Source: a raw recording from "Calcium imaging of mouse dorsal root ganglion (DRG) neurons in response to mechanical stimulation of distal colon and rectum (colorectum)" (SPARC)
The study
The authors image mouse dorsal root ganglia (T12 to S1) ex vivo, still connected to the colorectum in warm Krebs solution, to characterise how colorectal sensory neurons respond to chemical stimuli (acidic hypertonic solution, inflammatory soup) and where they lie. Distension and mucosal shear are applied first.

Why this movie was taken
It records the mechanical step in the L2 ganglion of mouse 20200907 (saline group; sex and age not given). The file name indicates graded colorectal distension (steps from 15 to 60 mmHg); onset times are not recorded. VGLUT2 sensory neurons express GCaMP6f (brighter when calcium rises); only a small share of a ganglion's neurons serve the colon. Left: widefield fluorescence, reduced in size. Right: same field, aligned, each spot's rise over baseline relative to its surroundings (black none, white 6%), lightly smoothed in space and time. It hides whole-field changes; focus shifts, movement or drifting debris can light it up, and rings or crescents are probably dust on the optics. 125 frames, one kept in 2 of 249, so brief events can be missed. No time stamps (complete recordings of the series last about 30 to 35 s); scale unknown.

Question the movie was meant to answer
Do any neurons in this ganglion change their calcium signal during colorectal distension, and if so which, when and how?

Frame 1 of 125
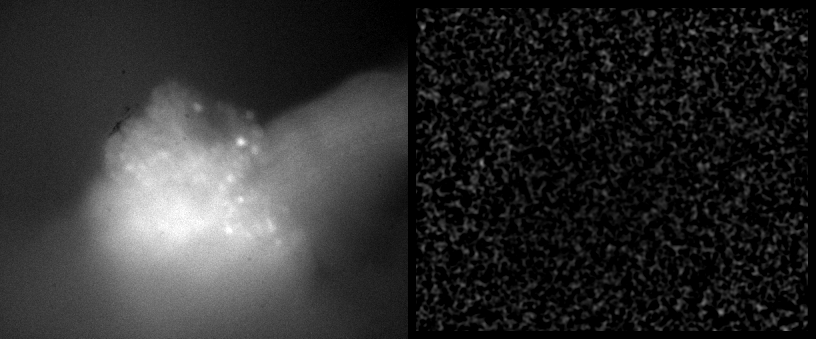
The L2 dorsal root ganglion is at rest as far as this frame can tell, with no cell body standing out as raising its calcium. The ganglion is the rounded mass, packed with sensory neuron somata, and the paler band leaving its side is probably the attached spinal nerve or root. Each neuron sends one axon that splits, one branch to a peripheral organ and one to the spinal cord, and only a small share of these serve the colon.

When distension stretches the colon wall, mechanically gated channels in the endings should depolarise them and start action potentials. Spikes that reach the soma open voltage-gated calcium channels, and GCaMP6f reports the calcium entry as a rise within a fraction of a second and a slower fall. Graded pressure thus tests which neurons respond, and at what threshold.

Several somata near the nerve exit are already bright, but one frame cannot separate high resting calcium from strong GCaMP6f expression, shallow position or damage. The diffuse glow probably comes from deeper, out-of-focus neurons and fibres. The relative-rise map shows only scattered speckle, inside and outside the tissue alike; its strongest fleck lies beyond the ganglion's edge, so it is not a neuron. Whether distension has begun is unknown.

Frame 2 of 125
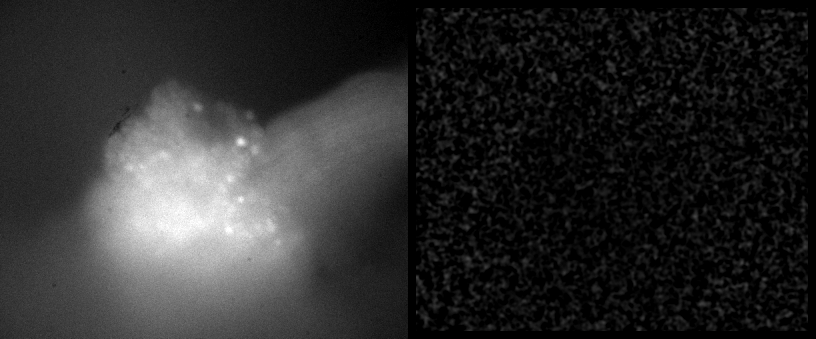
No neuron in the ganglion visibly changes its calcium over this interval, probably about a quarter of a second if this recording is as long as the others in the series. The bright somata near the nerve exit keep their brightness and none joins them. The relative-rise map still holds only fine speckle that does not settle on any cell body, and the fleck beyond the ganglion's edge has gone, which supports reading it as noise.

A soma that had just fired a burst would probably still be glowing, because GCaMP6f signals in cell bodies usually take longer than this to fade. The somata's steadiness therefore argues against a strong new burst here, but single spikes could be lost in the noise. It cannot yet tell high resting calcium from strong indicator expression, or show whether the colon is still undistended or pressed below these neurons' threshold.

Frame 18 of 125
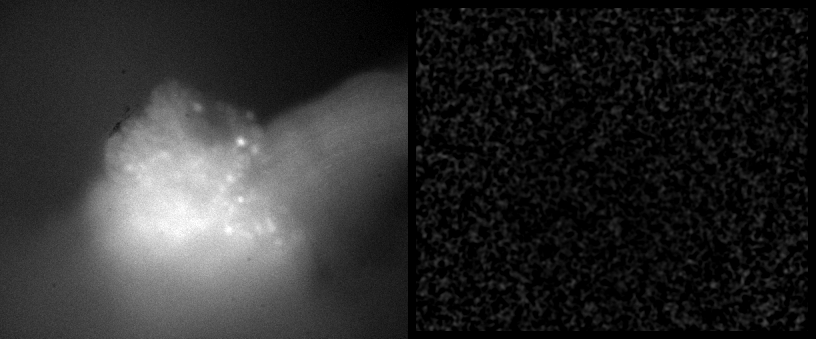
The ganglion stays quiet for roughly another four seconds: no soma gains calcium and holds it, and the bright neurons near the nerve exit keep their relative brightness. The relative-rise map still shows only flickering speckle, faintest over the brightest tissue. A brief fleck came and went outside the ganglion, so it was not a neuronal response.

This longer stretch says more than the last. In other work, many stretch-sensitive colonic afferents keep firing while the wall is held distended, and such a train would probably build up calcium in the soma over seconds. None of the resolvable neurons shows that here. Either the colon is not yet distended, the pressure is below threshold, or the few colonic neurons lie too deep, where out-of-focus glow would dilute a small rise. The bright somata's steadiness makes bursting activity unlikely as their cause, but steady high calcium or strong GCaMP6f expression remain possible.

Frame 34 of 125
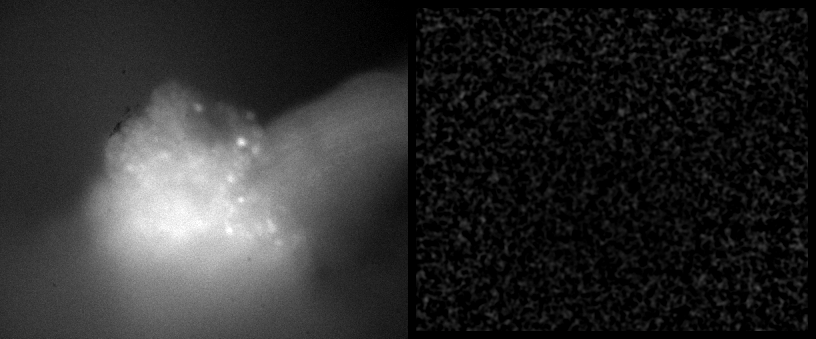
The ganglion is gently pulled during this interval, yet no neuron visibly raises its calcium. Over probably one to two seconds, somata and attached nerve slide together away from the ganglion's tip by less than a tenth of a soma's width, then stay displaced. Dust on the optics does not move, so the tissue did. Distension stretching the colon and tugging on its nerve is a likely cause: in another distension recording of this same ganglion, four such displacements come and go, as four pressure steps would predict. Without a pressure record, this stays an inference, and other movement of the preparation could do the same.

The somata near the nerve exit keep their relative brightness, and the relative-rise map shows only speckle that rearranges over nerve and bath alike. The quiet before the pull suggests that the resolvable neurons were firing little, as is usual for uninjured sensory neurons without a stimulus. If the pull marks distension, low-threshold colonic neurons should be firing by now, so either none lies in view or their calcium rise is too small to show.

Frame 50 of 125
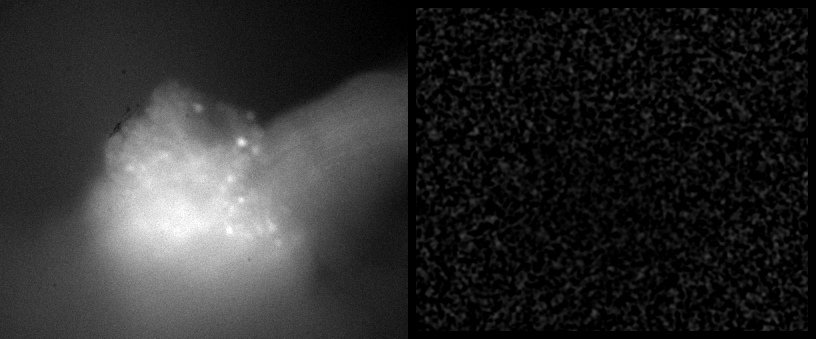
The ganglion stays in its displaced position for another three to four seconds, and its neurons remain quiet, so no resolvable soma has shown a calcium response through about the first 40% of the recording. The bright somata near the nerve exit keep their relative brightness, and the relative-rise map holds only changing speckle. If the displacement does mark distension, this is a sustained stretch that has driven no visible neuron.

Anatomy offers one possible reason. Neurons of the mouse distal colorectum have been traced to T13-L1 and L5-S1 [PMC6513768], so L2 lies just below the upper group. That upper group sends its axons through the splanchnic nerves, where mesenteric endings are found, and mesenteric and serosal endings answer stretch only at high threshold [PMC6288476]. L2 may therefore hold few neurons that distension can drive, and most of its other neurons serve different targets. This remains a guess, because the pressure at this moment is unknown and higher steps may still follow.

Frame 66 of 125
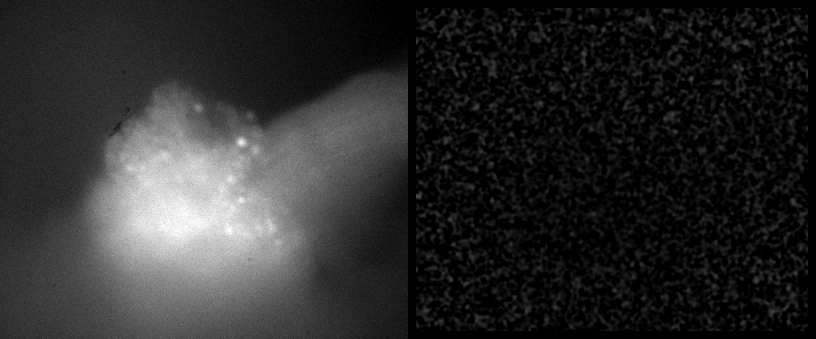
The ganglion still shows no calcium response, so its resolvable neurons have now stayed quiet through just over half the recording. The somata near the nerve exit hold their relative brightness, and the relative-rise map keeps reshuffling its speckle. A brief fleck in the bath is not neuronal. A faint patch now at the ganglion's edge, close to small somata by the nerve, is no stronger than flicker elsewhere and would count only if it persisted.

The speckle is weakest over the bright ganglion, and a soma brightening by about 3% against its surroundings should stand out there. That makes a strong, sustained response in a superficial neuron unlikely so far. Rapidly adapting afferents are harder to exclude: they may fire only a few spikes as the wall stretches, adding little calcium. The ganglion remains slightly displaced, by under a tenth of a soma's width, so whatever pulled it probably still acts; a held distension tugging through the nerve would fit.

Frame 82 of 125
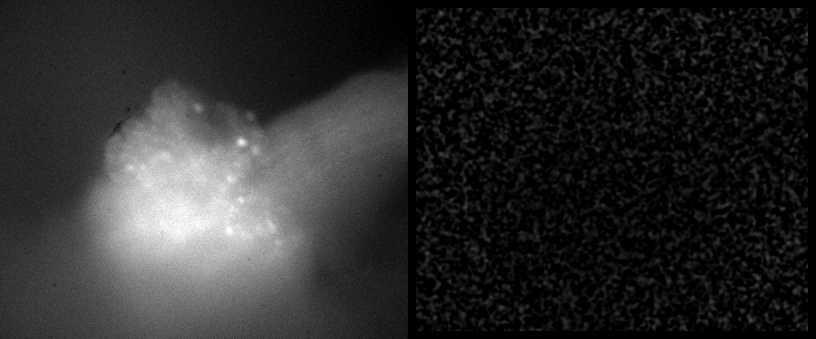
The ganglion is still quiet after another three to four seconds, so its resolvable neurons have shown no calcium response through about two thirds of the recording. The faint patch at the ganglion's edge near the nerve did not persist, so it was flicker and not the start of a response. The somata near the nerve exit keep their relative brightness, and the relative-rise map shows no soma-sized spot that lasts. The ganglion remains displaced, which fits a pull that is still held.

If that pull is distension, some colonic neurons here could still be present but unresponsive. In naive mice, about a third of the splanchnic afferents of the distal colon and rectum are mechanically insensitive until chemical or inflammatory mediators recruit them [PMC6288476]. The chemical stimuli used later in the study could reveal such cells; this recording cannot distinguish them from neurons that serve other organs. A higher pressure step, if one is still to come, could also recruit high-threshold afferents.

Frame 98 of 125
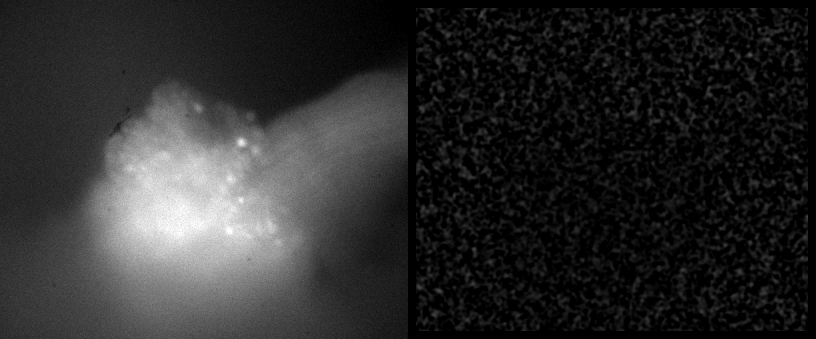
The ganglion's neurons still show no calcium response after another three to four seconds, which takes the quiet to nearly four fifths of the recording. The somata near the nerve exit hold their relative brightness, and no spot stays on a cell body in the relative-rise map. The tissue remains displaced, so there is still no sign that the pull on it has been released.

Silence at the soma need not mean silence at the colonic endings, because spikes must travel along an intact nerve and pass the axon's split to reach the cell body. Conduction through that split is generally reliable at rates slower than 5 to 10 Hz and fails more at higher rates [PMC4686302], so failure there might thin a train but is unlikely to erase a response. Fibres cut or damaged during dissection are a simpler way to silence a soma. This recording has no positive control, so a response of these neurons to a later stimulus would be needed to show that the pathway and indicator work.

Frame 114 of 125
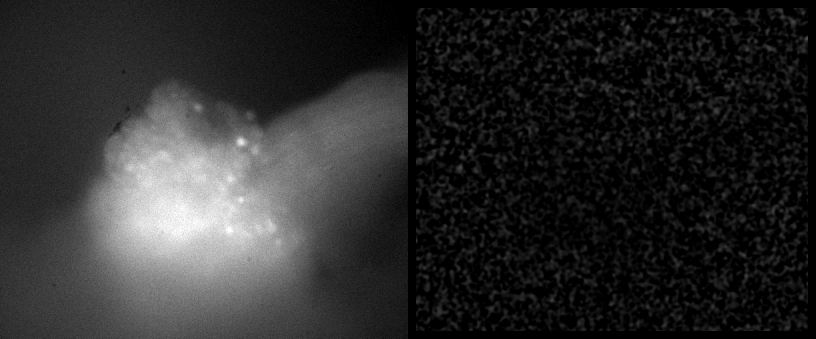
The ganglion springs back near the end of this interval, and its neurons stay silent before and after. Within about half a second the somata and nerve return most of the way to their starting position, much faster than they were first pulled. A released distension would do this, as the wall slackens and stops tugging on the nerve; the pressure itself is not recorded. The ganglion was displaced in all for about two thirds of the recording.

No soma brightens at the release, and the somata near the nerve exit keep their relative brightness. Brief flecks in the relative-rise map lie in the bath and are not neurons. Sampling alone could explain the silence: only a few dozen somata are sharp enough here to judge one by one. In L5 to S1 ganglia only 3.3% of VGLUT2-lineage neurons were traced to the colon [PMC6513768], and the share at L2 is probably lower still. This view may hold one colonic neuron or none, so it is weak evidence about L2 as a whole.

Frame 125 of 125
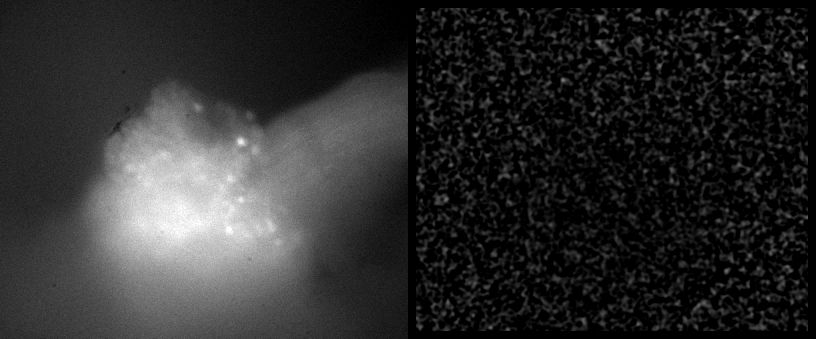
The ganglion's neurons end the recording as they began, with no calcium response in any resolvable soma over these last two to three seconds. The tissue stays close to its original position, so whatever pulled it has not returned. The somata near the nerve exit hold their relative brightness. The relative-rise map brightens in the final frame over bath, nerve and ganglion alike, probably because time-smoothing has fewer frames to average. A fleck near the ganglion's tip is barely stronger than one in the bath, so it does not count as a late response.

The movie's answer is negative but narrow: no visible L2 neuron showed a strong, lasting calcium rise, even while the ganglion was displaced for about two thirds of the recording, probably by distension. The likeliest reading is that few or no stretch-sensitive colonic neurons lay in view, with high thresholds, weak firing or damaged fibres as alternatives. A response shared by the whole ganglion is also unlikely, because its mean fluorescence only drifts down by about 1% as bath and nerve fade too, without a jump at the pull or the release. Pressure timing and responses to the later chemical stimuli would be needed to choose between the alternatives.

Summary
Sensory neurons of the L2 ganglion each send one axon that splits toward a peripheral organ and the spinal cord. When distension stretches the colon wall, mechanosensitive endings should fire, and spikes that invade the soma should open calcium channels and brighten GCaMP6f. In this recording, probably 25 to 35 s long, the resolvable neurons showed no such response. The ganglion did move: between frames 23 and 29 it slid, with its nerve, by less than a tenth of a soma's width, crept slightly further while displaced, and sprang most of the way back at frames 109 to 110. Dust on the optics stayed still, so the tissue was pulled, probably by the distended colon. Somata near the nerve exit kept their relative brightness through all of this. The relative-rise map held only shifting speckle, stronger over bath than over the ganglion, and its stronger speckle in frames 1 and 125 is probably a smoothing effect at the ends. With the movement corrected, no soma rose by more than about 1.5% against its surroundings, which is the noise level.

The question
The movie answers this partly. I saw no neuron change its calcium signal, so there is no responder to locate, time or describe, either at the likely onset of distension (frames 23 to 29), while it was held, or at its release (frames 109 to 110). A soma-sized rise of about 3% against its surroundings would have shown in most places, and the same measurement does find responding somata in an S1 distension recording and an L6 shear recording of the series. This makes a strong rise in a sharply visible soma unlikely. It does not exclude a few spikes, a brief event between frames, or a deep neuron blurred by out-of-focus glow. The pressures are unknown, and this ganglion has no positive control here, so the silence cannot show that L2 colonic neurons are insensitive to distension. Traced neurons of the mouse distal colorectum lie mainly in T13-L1 and L5-S1 [PMC6513768], so few may be present in L2.

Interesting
1. The ganglion is displaced once, for about two thirds of the recording, whereas another distension recording of the same ganglion shows four separate displacements with rests between. This one may be a single long distension, or rising steps without release. I am sure of the movement but not its cause. A synchronised pressure trace would settle it.

2. The brightest small somata gather near the nerve exit. They could be a subtype with high GCaMP6f expression or resting calcium, damaged cells, or simply shallow ones. I am sure of the grouping but not its cause. Ratiometric calcium imaging, a death dye and subtype staining would separate these.

3. A darker patch lies between the ganglion's tip and the nerve, with a few bright somata in and around it. It could be thinner tissue, a fibre-rich zone, or neurons lacking VGLUT2. I am sure it persists but unsure what it is. A confocal stack with a pan-neuronal stain and a GCaMP6f antibody would show whether unlabelled neurons fill it.

4. No resolvable neuron shows a clear spontaneous transient, which suggests little ongoing firing despite dissection. My confidence is moderate, because single spikes could be missed. Faster, longer imaging with nerve recording, then a high-potassium challenge, would test both quietness and responsiveness.

